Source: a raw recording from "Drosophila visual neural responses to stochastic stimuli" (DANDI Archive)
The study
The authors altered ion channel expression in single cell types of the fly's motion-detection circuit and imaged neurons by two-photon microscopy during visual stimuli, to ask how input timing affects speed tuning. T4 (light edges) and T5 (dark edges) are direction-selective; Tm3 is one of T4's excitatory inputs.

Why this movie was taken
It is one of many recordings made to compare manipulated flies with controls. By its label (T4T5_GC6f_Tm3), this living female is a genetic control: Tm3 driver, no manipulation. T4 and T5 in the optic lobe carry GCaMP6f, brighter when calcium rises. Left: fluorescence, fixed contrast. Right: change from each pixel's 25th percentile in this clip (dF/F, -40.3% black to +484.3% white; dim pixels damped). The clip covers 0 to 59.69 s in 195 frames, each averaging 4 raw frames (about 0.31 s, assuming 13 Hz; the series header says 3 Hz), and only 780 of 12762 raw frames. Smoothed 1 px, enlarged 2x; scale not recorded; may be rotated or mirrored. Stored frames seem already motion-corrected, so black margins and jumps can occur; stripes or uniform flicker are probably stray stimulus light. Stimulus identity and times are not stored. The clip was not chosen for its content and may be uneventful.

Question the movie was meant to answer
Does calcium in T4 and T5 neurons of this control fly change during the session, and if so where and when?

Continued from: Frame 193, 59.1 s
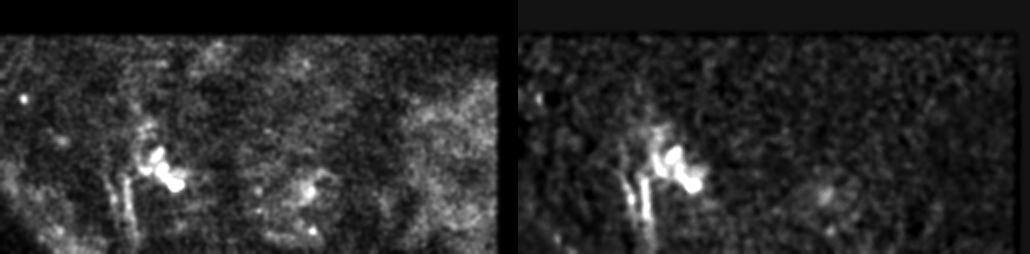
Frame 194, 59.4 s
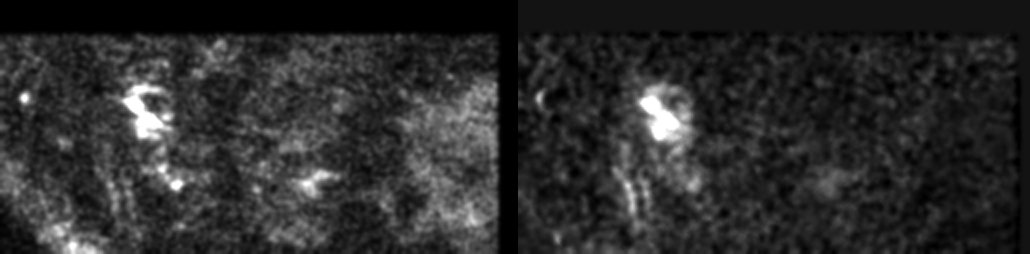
The fifth sweep moves on in the direction of the first two, so its start lies near the oblique band's edge of the field, as suspected at 59.1 s. T4 or T5 calcium is now concentrated in a compact lobed arbor further along the strip, where only faint branches were rising 0.3 s ago, and a weaker curved fringe around it may be neighbouring terminals or dendritic tips joining in. The swellings behind have fallen from the top of the dF/F scale to somewhat under half of their rise, about what GCaMP6f decay gives in one step. The paired thin processes fade but stay in place, as calcium clearance in fixed neurites would look.

This handover closely repeats 11.1 to 11.4 s, including the lobed arbor, which supports an edge driving successive columns. The end of the oblique band near the field's edge brightens too, by about two fifths, as it did at the same stage of the first sweep and in the third, all under rising light. That fits T4 neurites in the band. The patchy strip responds only weakly, and the dense neuropil stays at rest.

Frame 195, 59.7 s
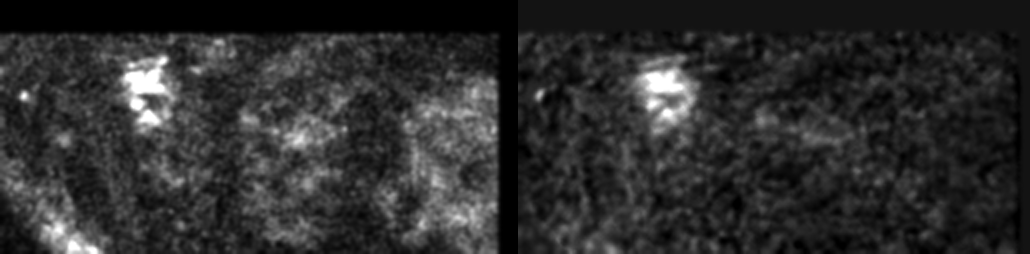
The fifth sweep is still advancing toward the tissue margin as the clip ends. T4 or T5 calcium is now strongest in a branched cluster just beyond the lobed arbor, and only two smaller swellings and a curved fringe stay bright on the near side. The paired thin processes have fallen to about a quarter above rest. In the patchy strip, the weak rise also moves toward the margin, as expected if one edge drives matching columns in both outer strips.

The signal breaks into short bars, much as at 11.7 s, 48 s earlier. That repeat points to the same fixed branches responding to the same part of a repeating stimulus. The oblique band's end near the field's edge is up by about two thirds, again as light rises, so T4 neurites probably respond there as well.

Calcium in this control fly therefore does change, in five brief local episodes 11 to 13 s apart, alternating with rising and falling display light. Steady bright and steady dark periods between them are quiet, so moving light and dark edges are the likely drive. The dense neuropil never clearly responds.

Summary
T4 and T5 neurons compare delayed signals from neighbouring points in space. Known physiology says preferred motion depolarises them and opens calcium channels, which GCaMP6f reports.

These cells were mostly at rest, with five brief calcium episodes beginning near 10.8, 22.8, 33.8, 45.8 and 58.8 s. In the first, second and fifth, activity passed from the oblique band's edge of the field toward the opposite tissue margin, along two outer strips. The third and fourth ran the other way, along two inner strips between them. Completed sweeps lasted about 1.5 to 2 s, and single sites lost about half their signal per 0.3 s, normal for GCaMP6f (PMC5138832). The fifth repeats the first 48 s later.

Stray display light, equal over bright and dim tissue, rose from about 9, 32 and 56 s and fell from about 20 and 44 s. Sweeps 1, 3 and 5 came with rising light and 2 and 4 with falling light. The best explanation is light and dark edges crossing the view in turn, first one way and then the other, driving T4 and T5 column by column.

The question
Yes, calcium in T4/T5 processes of this control fly changes, in five local episodes 11 to 13 s apart, in four adjacent strips. One end of the oblique band responds too, only in the three rising-light sweeps. The dense neuropil never clearly responds. The best evidence is 11.1 to 12.3, 22.8 to 24.0, 34.2 to 35.4, 46.2 to 47.7 and 58.8 to 59.7 s, set against quiet under both dark (28 s) and bright (40 s) screens. Two other Tm3 control flies show the same light cycle, with activity near most of the same times, so visual drive is well supported. The actual edges and their direction are inferred, T4 and T5 are separated only by the sign of the light change, and a single control cannot show any effect of manipulating Tm3.

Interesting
1. The four strips pair off: the outer two follow one direction, the inner two the reverse. Lobula plate layers 1 to 4 are known to prefer front-to-back, back-to-front, upward and downward motion (PMC5582866). Oblique motion, which combines horizontal and vertical components, could therefore drive layers 1 and 4 one way and 2 and 3 the other. I am sure of the pairing, fairly confident the strips are layers, and guessing about oblique motion. Layer-specific labels and recorded stimulus directions would test this.

2. The oblique band's end, and thin processes near it, respond mainly when light rises. The band may be medulla layer 10, where T4 dendrites lie, with T4 axons leaving it. My confidence is moderate. The silent dense neuropil may view another part of space or hold compartments where calcium changes little; that is a guess. T4-only labelling and an anatomical stack would help.

3. The two outer strips weigh light and dark differently: the one nearer the oblique band responds about four times more to rising light, while the patchy one responds more to falling light. T4 and T5 terminals may be unevenly sampled by this plane, or contrast polarity may affect the layers differently. My confidence is low, from one fly and one dark sweep in this direction. Imaging several depths would separate these.

